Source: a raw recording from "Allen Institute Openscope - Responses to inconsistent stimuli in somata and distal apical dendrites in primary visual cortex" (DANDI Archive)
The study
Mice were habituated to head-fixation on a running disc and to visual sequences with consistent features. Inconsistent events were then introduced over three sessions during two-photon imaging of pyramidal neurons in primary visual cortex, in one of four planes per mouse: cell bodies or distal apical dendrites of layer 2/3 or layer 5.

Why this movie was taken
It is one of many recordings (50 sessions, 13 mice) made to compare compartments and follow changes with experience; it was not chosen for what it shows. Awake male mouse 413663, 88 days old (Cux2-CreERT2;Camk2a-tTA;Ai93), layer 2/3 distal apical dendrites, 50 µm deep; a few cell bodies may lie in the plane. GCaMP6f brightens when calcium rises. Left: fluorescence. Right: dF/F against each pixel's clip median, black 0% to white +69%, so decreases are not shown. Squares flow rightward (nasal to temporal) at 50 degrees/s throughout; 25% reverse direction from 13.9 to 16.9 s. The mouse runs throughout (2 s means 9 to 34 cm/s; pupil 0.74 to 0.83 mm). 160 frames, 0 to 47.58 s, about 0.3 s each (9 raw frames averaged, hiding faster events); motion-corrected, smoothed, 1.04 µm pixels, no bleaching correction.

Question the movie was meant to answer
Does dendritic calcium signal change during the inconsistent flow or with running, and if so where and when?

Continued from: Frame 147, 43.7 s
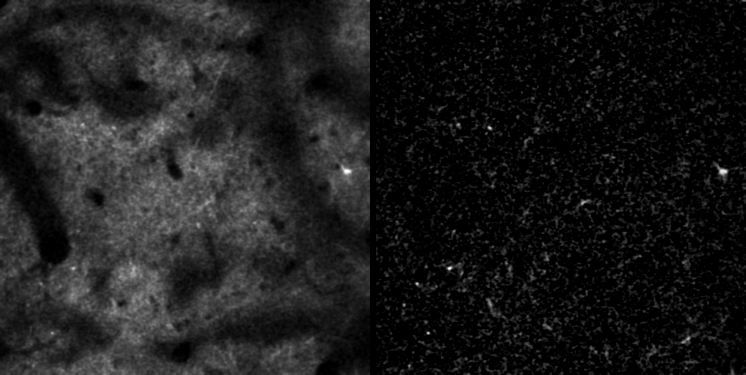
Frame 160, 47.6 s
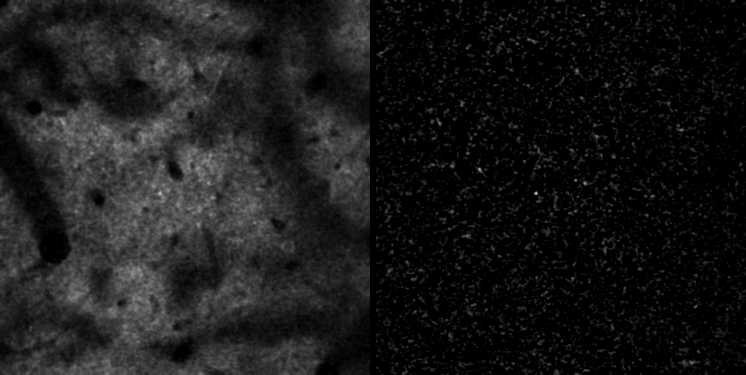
The edge neuron fires once more and several distant tuft segments return with it, then the plane quietens as the clip ends. Its core declines steadily from 43.4 s and is almost gone by 44.3 s, when a thick piece and spots light on the far side of the plane. At 44.6 s core and branches are again as bright as at 43.4 s, and by 44.9 s the branches have faded before the core. A fading calcium rise that merely left and re-entered focus would not return to full strength, so this is probably a second spike burst, about 1.2 s after the first. The small spot, short segment and central process seen 0.3 s after the first peak light again 0.3 s after the second; the same three sites also lit at 14.7 s. They may be a tuft with partly shared input that responds later, though two repeats cannot establish a sequence.

Other branches light centrally at 45.5 s, near silence follows at 46.4 s, short pieces appear at 47.0 s, and only a few spots remain at 47.6 s.

Over the clip, tuft activity stays sparse and brief, with no sustained plane-wide response to the one reversal. The mouse never stops, and two-second mean speed does not track the amount of activity, so running's effect cannot be isolated here.

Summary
Pyramidal neurons of layer 2/3 extend their distal apical tufts into this plane, where GCaMP6f reports calcium entering during synaptic input, back-propagating spikes or dendritic spikes. In other work, these tufts combine feedback with arousal-related signals.

Here most of the mesh stays quiet while small groups of branches light briefly, and several groups return as fixed sets: a branching node with an arch at 6.0, 8.4, 22.1, 26.0 and 39.8 s, a forked dendrite at 20.9, 24.2 and 40.7 s, and a pair of parallel processes at 14.1, 14.7, 15.9, 19.5, 24.5 and 33.5 s. One neuron at the lateral edge, either a superficial cell body or a thick trunk, fires strongly near 0.6, 7.2, 10.5, 12.0, 13.8, 27.5, 32.3, 37.1, 38.3, 43.4 and 44.6 s, and more weakly at 21.5, 34.7 and 39.8 s. A probable second neuron beside it is clearest at 32.6 and 43.1 s. The edge neuron's branches dim before its core, as at 11.1 s, probably because thin processes clear calcium faster.

Coactivation is broadest at 6.0, 13.8, 34.7 and 43.1 s. Near silence falls between bouts, as at 8.7 and 16.5 s, and the clip ends nearly quiet at 47.6 s.

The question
The movie answers this partly for the flow and very little for running. The tufts show no sustained plane-wide rise during the reversal: mesh brightness over those 3 s is within 1% of its usual level, and the mean number of bright segments (6.5 per frame against 4.8 over the clip) lies within the range of other 3 s stretches. Brief groups light at 14.7, 15.3 and 15.9 s, and the plane is almost silent at 16.5 s. The 16.8 s activity coincides with a motion-correction seam. The broad burst and the edge neuron's event at 13.8 s probably precede the reversal, though that averaged frame may overlap its onset. One reversal cannot exclude small, branch-specific or suppressive responses, since decreases are hidden in dF/F.

The mouse ran throughout. Two-second mean speed does not track the number of bright segments, and a bright bout at 10.5 s falls in the slowest window (9 cm/s). In a one-day-later recording of the same field, with the mouse still and its pupil smaller, bright segments were about a quarter as common or fewer. That fits a running or arousal effect, but day, state and axial brain movement differ too, and such movement can mimic running signals (PMC7318612).

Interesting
1. Fixed groups of branches recur seconds apart. Each may be one neuron's tuft, as layer 5 tufts usually light as a whole (PMC6974354), or several tufts sharing input. Confidence in the recurrence is high, in the cause moderate, because focus shifts could help reveal a set. Fast volumetric imaging with sparse labelling and a calcium-independent marker would separate these.

2. The edge neuron's branch signal is about 0.4 to 0.5 of its core's when it fires, but typically falls to about 0.2 within 0.3 to 0.6 s. The repeated order argues against chance focus shifts. It could reflect faster clearance in thin processes or later spikes confined to the soma. Confidence in the pattern is moderate to high, in the cause low. Unaveraged imaging with somatic patch recording would test it.

3. The pair of parallel processes lights three times in the 3 s reversal and not clearly in the 13.9 s before, but also three or more times afterward under consistent flow. It could respond to the changed direction or fire irregularly. Confidence in a link is very low, with one reversal and a group picked out afterwards. The edge neuron's silence from 15.6 to 20.9 s is no longer than its pause from 2 to 7 s. Aligning these signals to many reversals, with running speed and pupil size as covariates, would decide.

